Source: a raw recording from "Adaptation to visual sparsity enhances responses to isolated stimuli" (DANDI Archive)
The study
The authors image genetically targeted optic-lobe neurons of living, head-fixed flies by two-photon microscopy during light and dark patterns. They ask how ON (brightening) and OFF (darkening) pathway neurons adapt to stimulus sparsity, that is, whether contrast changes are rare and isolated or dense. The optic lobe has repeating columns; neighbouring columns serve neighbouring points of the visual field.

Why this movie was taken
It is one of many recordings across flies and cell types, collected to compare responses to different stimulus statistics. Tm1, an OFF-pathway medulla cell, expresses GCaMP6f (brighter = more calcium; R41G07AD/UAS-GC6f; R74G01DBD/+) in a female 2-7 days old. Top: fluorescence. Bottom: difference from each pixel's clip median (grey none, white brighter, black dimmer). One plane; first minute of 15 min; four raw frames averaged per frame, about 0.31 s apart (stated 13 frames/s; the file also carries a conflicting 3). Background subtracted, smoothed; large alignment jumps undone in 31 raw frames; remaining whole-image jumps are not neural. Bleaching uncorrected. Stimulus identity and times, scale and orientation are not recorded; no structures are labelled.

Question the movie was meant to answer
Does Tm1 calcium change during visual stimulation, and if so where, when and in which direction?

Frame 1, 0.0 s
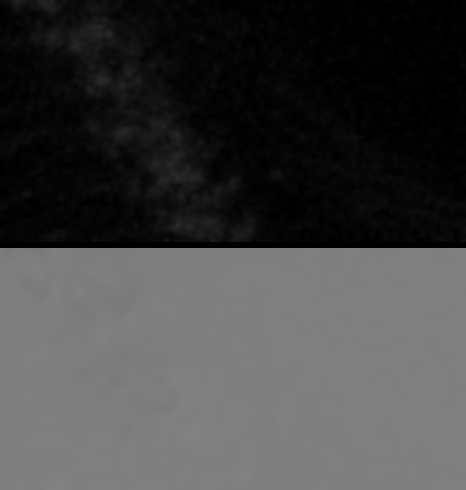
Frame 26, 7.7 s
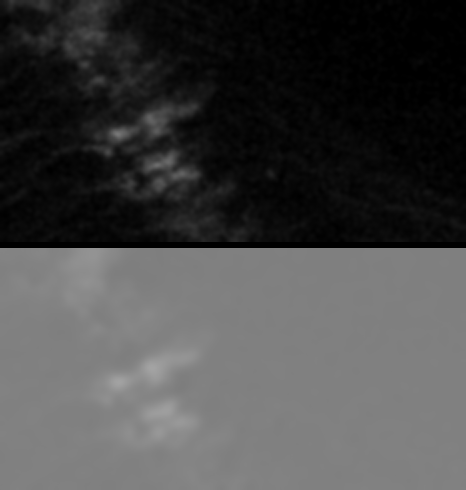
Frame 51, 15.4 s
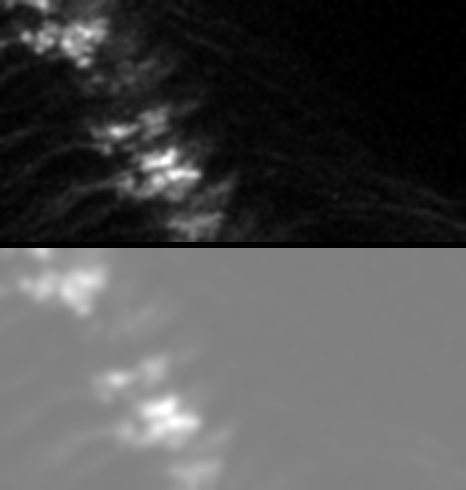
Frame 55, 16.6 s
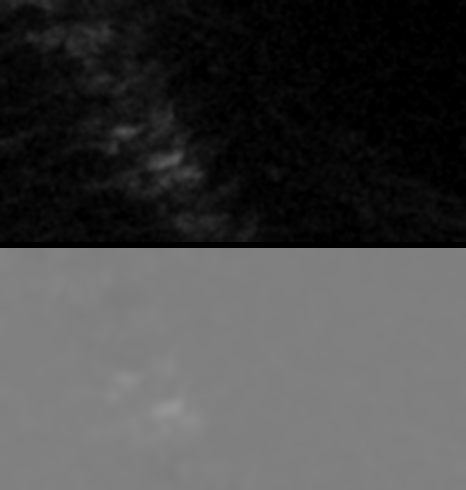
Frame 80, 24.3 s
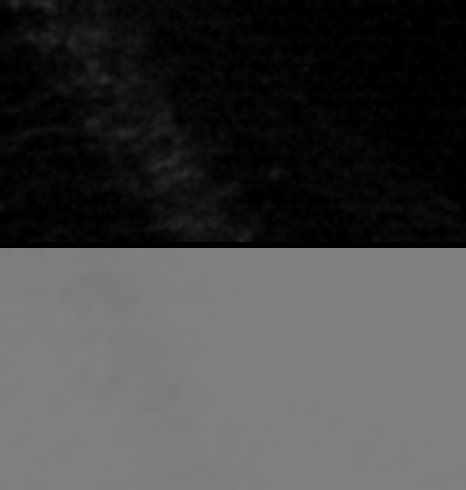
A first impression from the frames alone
A regular 2.1 s Tm1 rhythm appears early and then stops, and it is not clearly present in the Tm2 recording used for comparison. Seen: after a weak plateau (0.6-3.7 s), seven broad calcium responses come about 2.1 s apart until about 17.5 s, in overlapping clusters, and then stop. According to my summary, a Tm2 recording from another fly shares the 0.3-4 s rise and the order and timing of the four sweeps, but does not clearly show the rhythm; I have not re-examined that movie here. Inference: if the stimulus was shared, something specific to this cell type, receptive-field location or animal creates the beats. Candidates are a periodic stimulus that Tm1 follows better than Tm2, different stimulus content over the imaged columns, a circuit or state rhythm, or retinal or body movement shifting a fixed pattern across the columns. The steady period makes a stimulus the simplest explanation.

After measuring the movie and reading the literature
Tm1 beats follow a flashing light
In one fly, all seven regular 2-second pulses in these visual neurons came just after a screen went dark, as shown by faint stray light in the image corner, and the comparison fly was shown the same flashing.

Tm1 cells belong to the fly's OFF pathway and are expected to brighten when the world darkens (established; PMC8371135). The first reader saw seven regular pulses in Tm1 and asked whether they came from a stimulus, the circuit, or movement, noting that a Tm2 recording lacked them.

What could not be tested comes first: there is no stimulus log, no second Tm1 fly with this stimulus among the movies, and the retina was not imaged.

The pulses are real: seven of seven, 2.01-2.17 s apart, and absent from later windows. The columns beat nearly together. Image shift is not periodic, and the beat survives registration. Averaging four raw frames blurs timing to 0.31 s but cannot create a 2.1 s beat.

The movie carries a trace of the screen. In the corner farthest from tissue, leftover stray light switches on and off seven times. A Tm1 peak follows seven of seven light-offs by 0.32-0.61 s. A periodic train alone could not tell a prompt OFF response from a delayed ON response, so I used single steps. One isolated light-on, at 21.0 s, gives no rise in the next 2 s; one isolated light-off, near 57.5 s, gives a clear rise. The corner signal is not leaked fluorescence: it is opposite to calcium, and unchanged in four of four larger sweeps.

Other flies give the control. The Tm2 movie and one Mi1 movie carry the same seven-cycle train, starting within half a second; another Tm1 movie has steady stray light and no such beat. So the comparison fly did see the flicker. The first reader's preferred guess, a periodic stimulus, is right; the idea that something particular to cell type or animal creates the beats is not needed, although it may shape how strongly each recording follows them.

Some measurements fit less well. In 18 of 98 bin-by-cycle cases the rise begins before the measured light-off, in some upper bins of the first two cycles by up to 0.44 s. The stimulus may therefore not be uniform over the field. Small timing irregularities of offs and peaks correlate only 0.40.

Tm2 has a weak 1 s component, half the stimulus period. That would fit responses to both light changes, but it fails a search-wide test (p 0.13), step averages are small, and it is one fly. I treat it as a lead only.

The source paper could not be opened. An OFF cell following light-offs is ordinary, so interest is low.

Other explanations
1. Circuit or state rhythm: 7 of 7 beats follow a light-off step and two other flies carry the same train. Probability 0.01.
2. Retinal or body movement shifting a fixed pattern: image shift not periodic, bins synchronous; retinal movement not measured. Probability 0.01.
3. Stray light or its subtraction making the beat: calcium is anti-phased to stray light, has column texture and does not change when the light comes on alone at 21.03 s. Probability 0.01.
4. Delayed ON response: no rise after the isolated ON at 21.03 s, though that is one event after 4 s of dark. A mixed contribution in the upper bins is not excluded. Probability 0.05 as the main drive.
5. For the Tm1-Tm2 difference, Tm2 saw no such stimulus: excluded for the light train, which the Tm2 corner also shows (R2 0.72-0.74). Cell type, receptive-field position, fly, and image quality remain, and one fly each cannot separate them. Tm2 responding at both light changes is only a lead: rises after 5 of 7 ons and 6 of 7 offs, small (0.008 and 0.023 on about 0.15), period search p 0.13. In 27 still frames of 42, R2 at 1.0 s is 0.35, so image shift alone is not an obvious cause, but that uses fewer points.

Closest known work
Nearest: PMC8371135 (opened in passages). Same: GCaMP6f imaging; Tm1, Tm2, Tm4 and Tm9 all respond positively to OFF bars, and Tm1 did not respond to ON bars, as with the isolated ON here; full-field flashes drive Tm4 and Tm9 at OFF. Differs: Tm2 responded negatively to ON bars, which does not favour a positive Tm2 ON response; the passages read show no 2 s flash train in Tm1.
PMC13211874 (opened in passages): periodic 5 s ON, 5 s OFF full-field flashes with Mi1 GCaMP6f responses; other cells, slower stimulus.
Left as new: nothing secure; only the unproven Tm2 lead.

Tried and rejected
Dark-region mean over the dimmest quarter of the field was contaminated by tissue in some movies and hid the periodicity in Tm1; the farthest corner resolved it. Horizontal stripe amplitude did not follow the period (R2 0.04-0.20). Whole-image shift rejected as cause. Travelling wave rejected by near-uniform phase. Tm2 focus index has modest R2 0.13 at 1.0 s and 0.20 at 2.05 s, and shift R2 up to 0.11 at 1.0 s, so slight Tm2 image changes are not excluded. Mi1 726 peaks early at 4.6 and 6.5 s, each after a light-on step, then a sustained rise from about 8 s hides later cycles: only 3 of 7 ons show a clear rise.
Averaging: four raw frames are averaged per frame (0.31 s), which limits lag precision but cannot create a 2.1 s beat; per-frame background subtraction reduces stray light in proportion to every pixel and cannot explain anti-phased, column-textured signal. The clip is the first minute of 15, so later repeats were not examined. A first script failed on a library argument.

